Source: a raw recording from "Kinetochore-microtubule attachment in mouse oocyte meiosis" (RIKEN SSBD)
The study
The authors ask how the stability of kinetochore-microtubule attachments is controlled during meiosis I in mouse oocytes, looking at Aurora B/C kinase, the phosphatase PP2A-B56 and the stretching of bivalents (paired homologous chromosomes).

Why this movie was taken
It is one of a set of recordings of oocytes expressing 3mEGFP-PP2A-B56ε, with or without monastrol, a kinesin-5 (Eg5) inhibitor that interferes with bipolar spindle formation. The set mixes both conditions; which one this oocyte had, and any time of drug addition, are not recorded ("monastrol" in the file name does not settle it). Left: fluorescence, maximum projection of 25 planes 1 µm apart; green is the PP2A-B56ε fusion, magenta is unnamed and marks chromosomes or kinetochores. Right: transmitted light, middle plane only. Confocal, 30 µm field, 45 frames about 15.1 min apart, 0 to 662.7 min; the stage at the start is not recorded. 14 frames are missing and black. Smoothed, gamma 0.8, fixed contrast per channel, so a weak channel may show mostly background; bleaching is uncorrected. Whole-field jumps are probably microscope re-centring. The projection hides depth.

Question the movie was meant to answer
Where is PP2A-B56ε relative to the magenta-marked structures, does its signal there change over time, and does this differ with monastrol?

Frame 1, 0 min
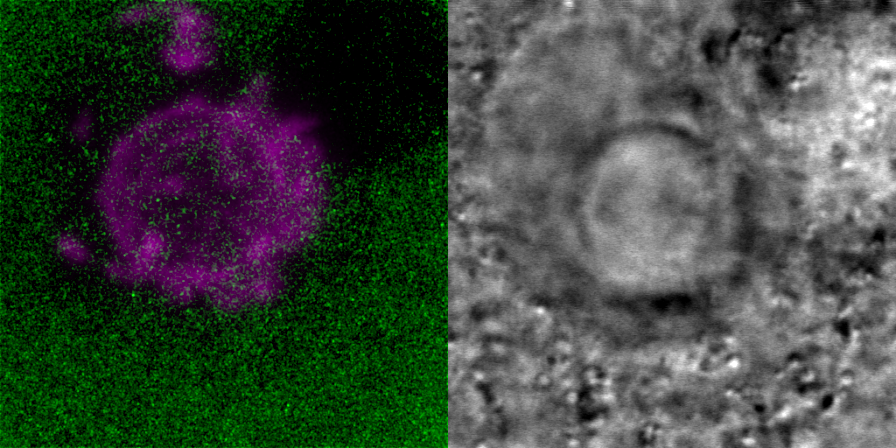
This is a mouse oocyte, probably still in prophase I arrest with its nucleus (the germinal vesicle) intact. Transmitted light shows a smooth nuclear area holding a large round nucleolus about 10 µm across, beside granular cytoplasm. The magenta marker forms a shell with brighter clumps around the nucleolus, plus a few separate patches, so it most likely labels chromatin, in the "surrounded nucleolus" arrangement typical of fully grown, meiotically competent oocytes.

In other work, when CDK1 activity rises, the nuclear envelope breaks down, chromatin condenses into 20 bivalents, and a spindle assembles without centrioles. Kinetochore attachments start unstable: Aurora B/C phosphorylates the microtubule-binding proteins, and PP2A-B56, one pool of which is recruited to kinetochores by BubR1, opposes it so that attachments can stabilise. Spindle forces stretch the bivalents, but in mouse oocytes Aurora B/C stays at kinetochores even under tension, and PP2A-B56 has been proposed to build up there on a timer that does not need tension [PMC7072534]. Monastrol would weaken bipolar force by inhibiting kinesin-5, so the movie can test whether phosphatase recruitment depends on that stretch; this oocyte's treatment is unknown.

For now there are no spindle attachments to regulate. PP2A-B56ε is diffuse, strongest in the cytoplasm and weaker around the chromatin, with no kinetochore-like foci; grains over the shell look like noise. The empty corner lies against a bright refractile body in transmitted light, so it is more likely a droplet in or against the oocyte than space outside it.

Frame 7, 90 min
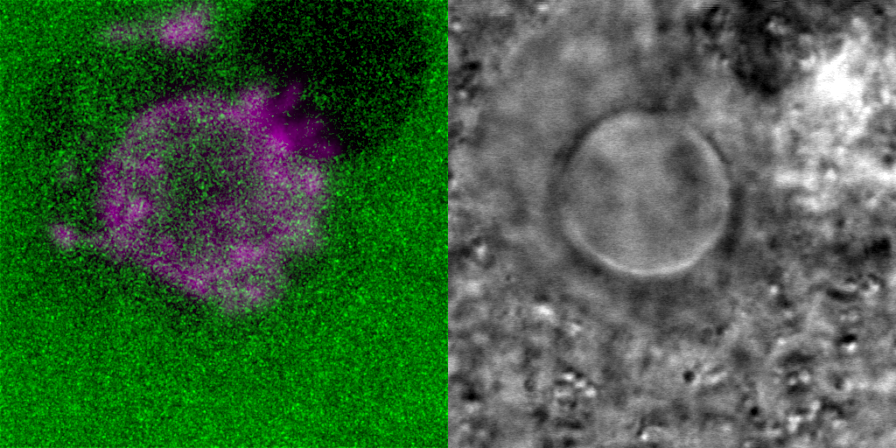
The oocyte is still holding its nucleus, while PP2A-B56ε builds up in its cytoplasm. The fusion's signal rises steadily from frame to frame despite any bleaching, roughly doubling while transmitted light stays level, probably because injected mRNA is still being translated, though how it was expressed is not recorded. PP2A-B56ε stays weaker in the nuclear area, so the envelope is probably still keeping it out. The increase over the chromatin may be cytoplasm above and below, included by the projection.

Granules still stay out of the smooth nuclear area, and the nucleolus remains round; its sharper edge probably reflects focus. In other oocytes nucleoli disassemble around envelope breakdown, so this one has probably not resumed meiosis. Chromatin still surrounds the nucleolus, without bivalents or phosphatase foci.

The empty corner is now a sharply rounded void about 12 µm across, with cytoplasmic PP2A-B56ε on its far side. Its shape and the refractile body beside it fit a droplet that excludes the protein, perhaps oil left by microinjection.

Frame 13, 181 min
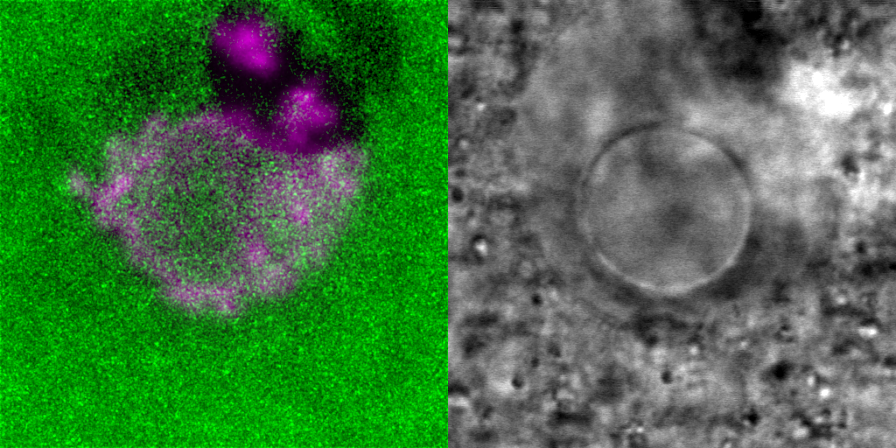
The oocyte still appears held at the germinal vesicle stage. Its nucleolus remains round and about 11 µm across, cytoplasmic granules stay out of the surrounding nucleus, and no bivalents have condensed. Competent mouse oocytes released from arrest usually break down the nucleus within about two hours, and three siblings from this set had done so by about 105 min on their own clocks; this one is late, perhaps because it is still inhibited, less competent or damaged. Kinesin-5 inhibition alone would not be expected to hold it here.

The chromatin region has spread from roughly 16 to 20 µm, mostly on one side, perhaps through loosening or a change of view as the nucleus shifts. PP2A-B56ε continues to rise diffusely, including over the chromatin, without foci.

The round void keeps its sharp outline and its size of about 12 µm, though PP2A-B56ε signal appears inside it by 120 min and fills part of it by 181 min. The chromatin marker looks brighter where the void remains. A droplet that bends light could produce both, so I would not read this as condensation.

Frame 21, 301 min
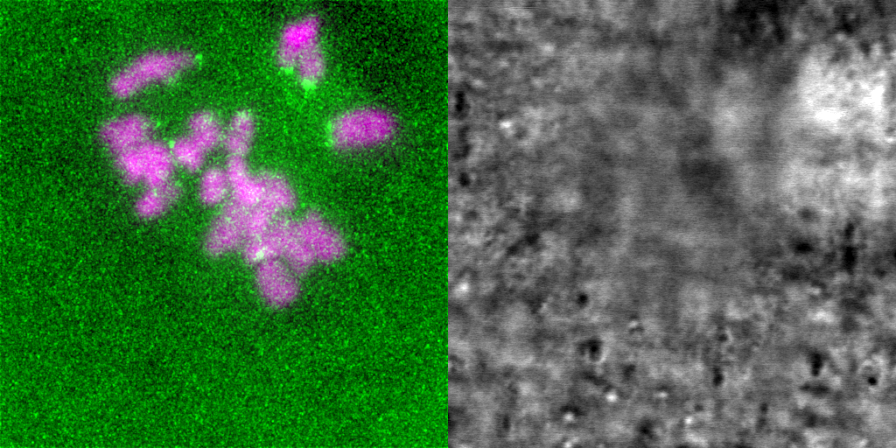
The oocyte has resumed meiosis, and PP2A-B56ε has been recruited to its chromosomes. Chromatin brightens and begins to clump by 211 min, while the nucleolus is still round and sharply outlined. By 226 min the chromatin has condensed into thick clumps and the sharp nucleolar outline is gone, though a smooth nuclear area still partly excludes the fusion. By 256 min its border is lost and PP2A-B56ε fills the space between chromosomes, so the envelope probably broke down in between. This argues against the oocyte being incompetent. The dark patch beside the refractile body outlives the nucleus, which supports a droplet rather than nucleoplasm.

PP2A-B56ε foci appear by 256 min while the diffuse signal dims, so overall brightening does not explain them. They sit at chromosome ends, where telocentric mouse chromosomes carry their centromeres. They are probably kinetochores, although in human cells B56ε can bind the centromere protein Sgo2 [PMC6398977], and the two sites are not resolved here. By 301 min the clumps are resolving into probable bivalents. Several outer ones point their foci inward, one with two on the same side, perhaps toward a shared microtubule centre.

Between the bivalents, diffuse PP2A-B56ε is now about 25% brighter than in the cytoplasm outside, where before breakdown it was dimmer. The fusion probably collects in a forming spindle region. In a sibling oocyte the same glow takes the shape of a bipolar spindle. Recruitment to the chromosomes thus precedes any evident bipolar stretching; both early prometaphase and a monopolar, monastrol-like spindle would fit.

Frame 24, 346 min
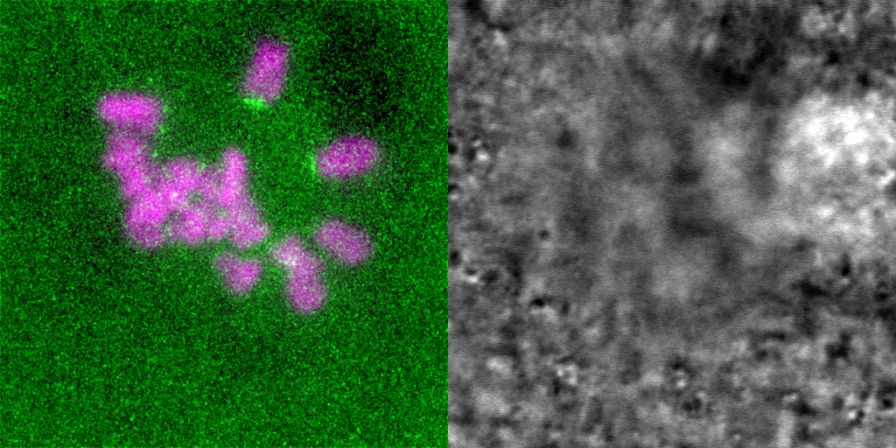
The oocyte is now arranging its bivalents around a central chromosome-free zone, without pulling them between two poles. Several chromosomes separate from the lower end of the cluster, so the bivalents form an incomplete ring around a clear space 5–6 µm wide. They also become shorter and more rounded, through further condensation or rotation.

The two best-isolated outer bivalents keep PP2A-B56ε on their inward ends for the whole 45 minutes. The upper one's two foci merge into one, then a broad band, so both homologues' kinetochores probably face the same centre. This stable orientation suggests microtubules hold them. No microtubule marker is present, but diffuse PP2A-B56ε stays about 15–25% brighter inside the ring than outside, as expected if the ring encloses a spindle region. The phosphatase thus stays recruited without visible bivalent stretching; other foci are fainter or hidden in the crowded cluster.

The inward orientation makes a monopolar array somewhat more likely. However, in untreated oocytes microtubules first form an apolar sphere, with chromosomes on its surface, before kinesin-5 sorts it into two poles [PMC12457643], so the treatment remains unresolved.

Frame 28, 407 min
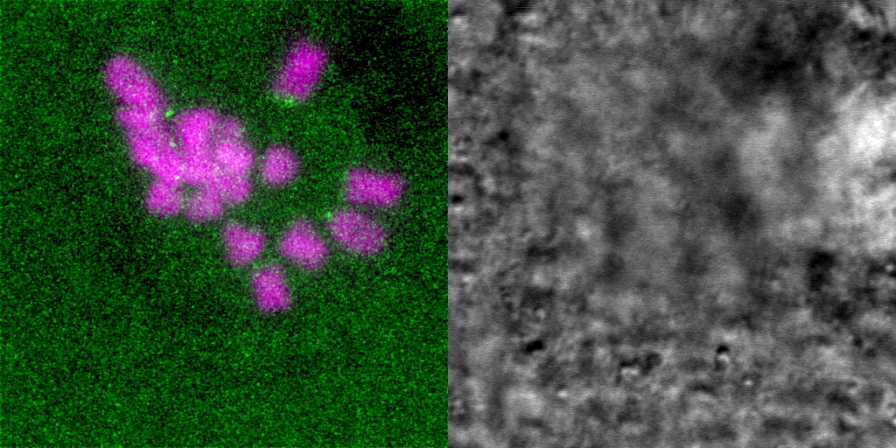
The oocyte keeps its bivalents around the chromosome-free zone, still without a metaphase plate or sustained stretching. They become more distinct: the lower chromosomes resolve into separate bodies, and by 392 min a small round one stands apart from the cluster, perhaps a bivalent seen end-on.

The upper bivalent briefly opens into two inward-pointing arms at 361 min, with one strong PP2A-B56ε focus between and below their tips. This supports both homologues facing one centre. The upper-left bivalent swings while its focus stays on the inward side, as expected if microtubules are holding or pulling its kinetochores. A prometaphase ring on a bipolar spindle viewed along its axis could still look similar, so the treatment remains unresolved.

PP2A-B56ε persists on the upper bivalent as a band, though by 392–407 min it is about a third weaker, and its right-hand neighbour's focus becomes hard to detect by 407 min. Since the diffuse signal dims by a similar fraction, bleaching, weaker illumination or rotation could explain this as well as phosphatase release.

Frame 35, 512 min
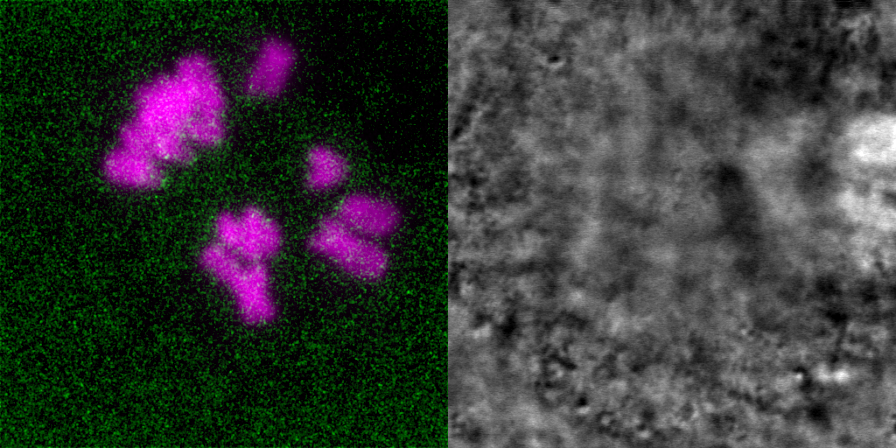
The oocyte still builds no metaphase plate; instead its ring breaks into uneven groups. Bivalents form a chain along one side at 422 min, which splits by 452 min, and its two parts lie about 4 µm apart by 512 min. Isolated bivalents stay whole, so this is not anaphase. Roughly 4.5 hours after envelope breakdown, untreated mouse oocytes would usually have aligned their chromosomes. This strengthens the case for failed bipolarity, as under monastrol, although a damaged oocyte could also fail to align them. The groups may share microtubule bundles or simply stick together.

The upper bivalent's PP2A-B56ε band weakens by almost half between 407 and 422 min and is undetectable by 452 min, while the diffuse fusion dims by only about 15%. Bleaching alone therefore does not explain this loss; local release or a turned kinetochore could. The loss is not general: a patch remains between lower chromosomes at 422 min, and distinct foci mark the inner edge of the upper group at 467 min. Later fading is harder to read: by 512 min the whole cytoplasm is much dimmer, leaving only faint specks at cluster edges, so weak kinetochore recruitment could be missed. Part of this dimming is probably weaker illumination, because transmitted light falls at the same time.

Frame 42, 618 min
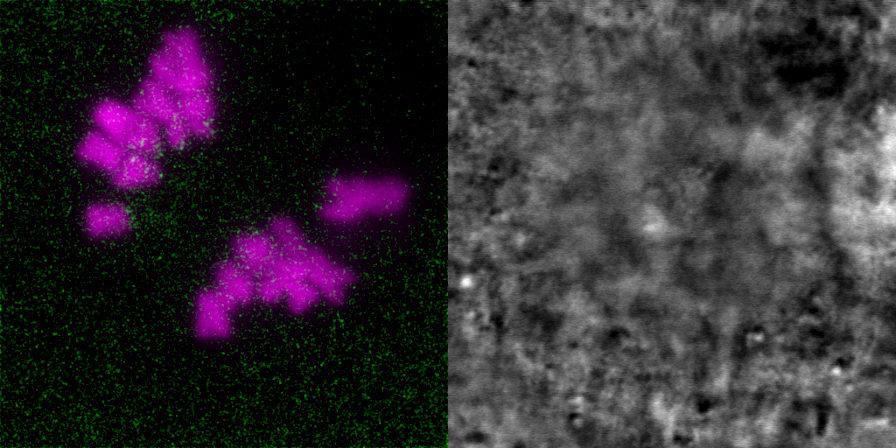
The oocyte still has neither aligned nor segregated its chromosomes about six hours after envelope breakdown; it keeps regrouping whole bivalents around a widening centre. The isolated upper bivalent joins the upper cluster by 557 min, another leaves that cluster's lower end, and several lower chromosomes merge by 618 min. The gap between the two main groups widens from roughly 4 to 6.5 µm.

This is unlikely to be anaphase: separation is slow, bivalents remain outside both groups, and kinetochores face inward rather than toward opposite poles. The departing bivalent shows this best, with two close PP2A-B56ε foci on its inner edge at 572 min and signal still there at 587 min. A monopolar array pushing arms outward while holding kinetochores near its centre would fit, though no microtubules are labelled.

These foci show that the late fading noted earlier was not complete loss from all kinetochores. By 618 min they are barely detectable, but the diffuse fusion has dimmed too. Its signal rises briefly at 557 min and then falls in step with the transmitted light, so changing illumination, as well as bleaching or protein loss, could explain this without regulated release.

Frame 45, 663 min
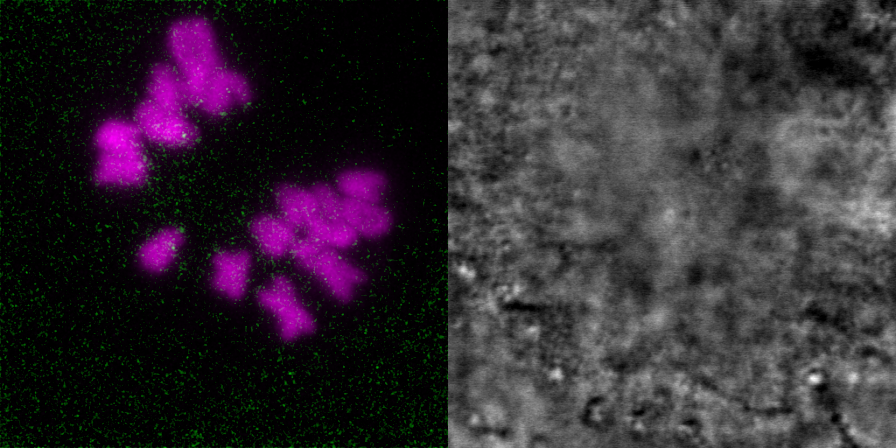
The oocyte ends the movie still in a prometaphase-like state, with whole bivalents arranged around a chromosome-free centre and no metaphase plate. The gap between the two main groups stays near 6–7 µm, so the earlier widening has not continued, further evidence against anaphase. Instead, two bivalents peel away from the lower group, the right-hand outlier joins it, and the lone left bivalent moves until it lies about 3 µm from the upper group, filling part of the ring.

That lone bivalent also swings by about 45° until its long axis points toward the centre, while weak PP2A-B56ε specks recur at its inner end. Similar specks recur on inner edges of the upper chromosomes, so some kinetochores probably retain phosphatase, though the signal is close to noise. A monopolar array could hold them this way without stretching the bivalents.

The movie ends about seven hours after envelope breakdown. Untreated mouse oocytes can enter anaphase later than this, although one sibling in this set separated its homologues after only 5–6 hours, so the missing alignment is more telling than the missing segregation. Without labelled microtubules or a treatment record, monastrol remains possible but unproven.

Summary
During meiosis I, a mouse oocyte must condense its chromosomes into bivalents and attach them to a spindle. PP2A-B56 is known from other work to stabilise attachments by opposing Aurora B/C. This oocyte kept its nucleus through at least 211 min, with chromatin around a round nucleolus and PP2A-B56ε accumulating mainly in the cytoplasm. Chromatin had condensed by 226 min, and the nuclear envelope probably broke down between 226 and 256 min, about two hours or more later than in three siblings. PP2A-B56ε foci, probably at kinetochores, were present by 256 min. From 301 to 346 min, outer bivalents held these foci on their inner ends around a chromosome-free centre, where the diffuse fusion was about 15–25% brighter than outside, probably marking a spindle region. The ring broke into groups by 512 min and was still rearranging at 663 min, without a metaphase plate or anaphase. Foci weakened from about 392 min as the diffuse fusion dimmed. Microtubules probably held the kinetochores near a common centre. A monopolar, monastrol-like spindle fits this layout, but a damaged oocyte could also fail to align, and neither spindle nor treatment is documented.

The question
The movie answers partly. Before envelope breakdown (0 and 181 min), PP2A-B56ε shows no foci on the chromatin. From 256 min it concentrates at chromosome ends, most clearly on the inner ends of outer bivalents at 301–346 min, without evident bipolar stretching. The signal therefore changes: it appears around breakdown, persists for at least 45 minutes on two bivalents, then weakens. The upper bivalent's loss between 407 and 452 min exceeds the roughly 15% diffuse dimming, suggesting local release or rotation, while foci remain on the upper group at 467 min. Later fading (512, 663 min) cannot be separated from bleaching, weaker illumination or protein loss, and foci show clearly on one bivalent at 572 min.

The effect of monastrol is not answered, because treatments are unrecorded. Siblings still give context. Two never aligned, kept inward-facing foci, and those foci grew for hours while the diffuse fusion fell; so phosphatase can build up without bipolar alignment, as a tension-independent timer would predict [PMC7072534]. A third showed strong foci soon after breakdown, built a bipolar spindle and entered anaphase, with foci weakening on stretched bivalents. This oocyte matches neither pattern: its foci are few and do not grow.

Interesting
1. Bivalents differ in PP2A-B56ε: at 346 min, two outer ones carry clear foci while several lower ones show little, and no more than about 14 foci stand above noise in any frame after breakdown, against 40 or more in the two non-aligning siblings. Kinetochores might differ in attachment or checkpoint state, recruitment might be defective here, or some foci may be hidden or turned. Confidence is low to moderate. A kinetochore marker, BubR1 staining and cold-stable microtubules, measured per kinetochore in 3D, would test this.

2. Bivalents collect into two groups, separated by about 6.5 µm by 618 min, yet remain whole. Shared microtubule bundles, chromosome adhesion or pushing on their arms could cause this. The grouping is clear, its cause is not. Live tubulin imaging, followed by nocodazole or Ki-67 depletion, would help separate these explanations.

3. Diffuse PP2A-B56ε gathers where a spindle would lie: weakly inside this oocyte's ring, and up to about twice the surrounding level in the bipolar sibling's spindle. It might bind microtubules or spindle proteins, or simply fill a region cleared of organelles. The enrichment is clear, its meaning is not. EGFP alone as a control, tubulin imaging and nocodazole would test it. The overall rise until about 181 min probably reflects synthesis. The later fall is shared by siblings and partly follows transmitted light, so regulated loss is doubtful.

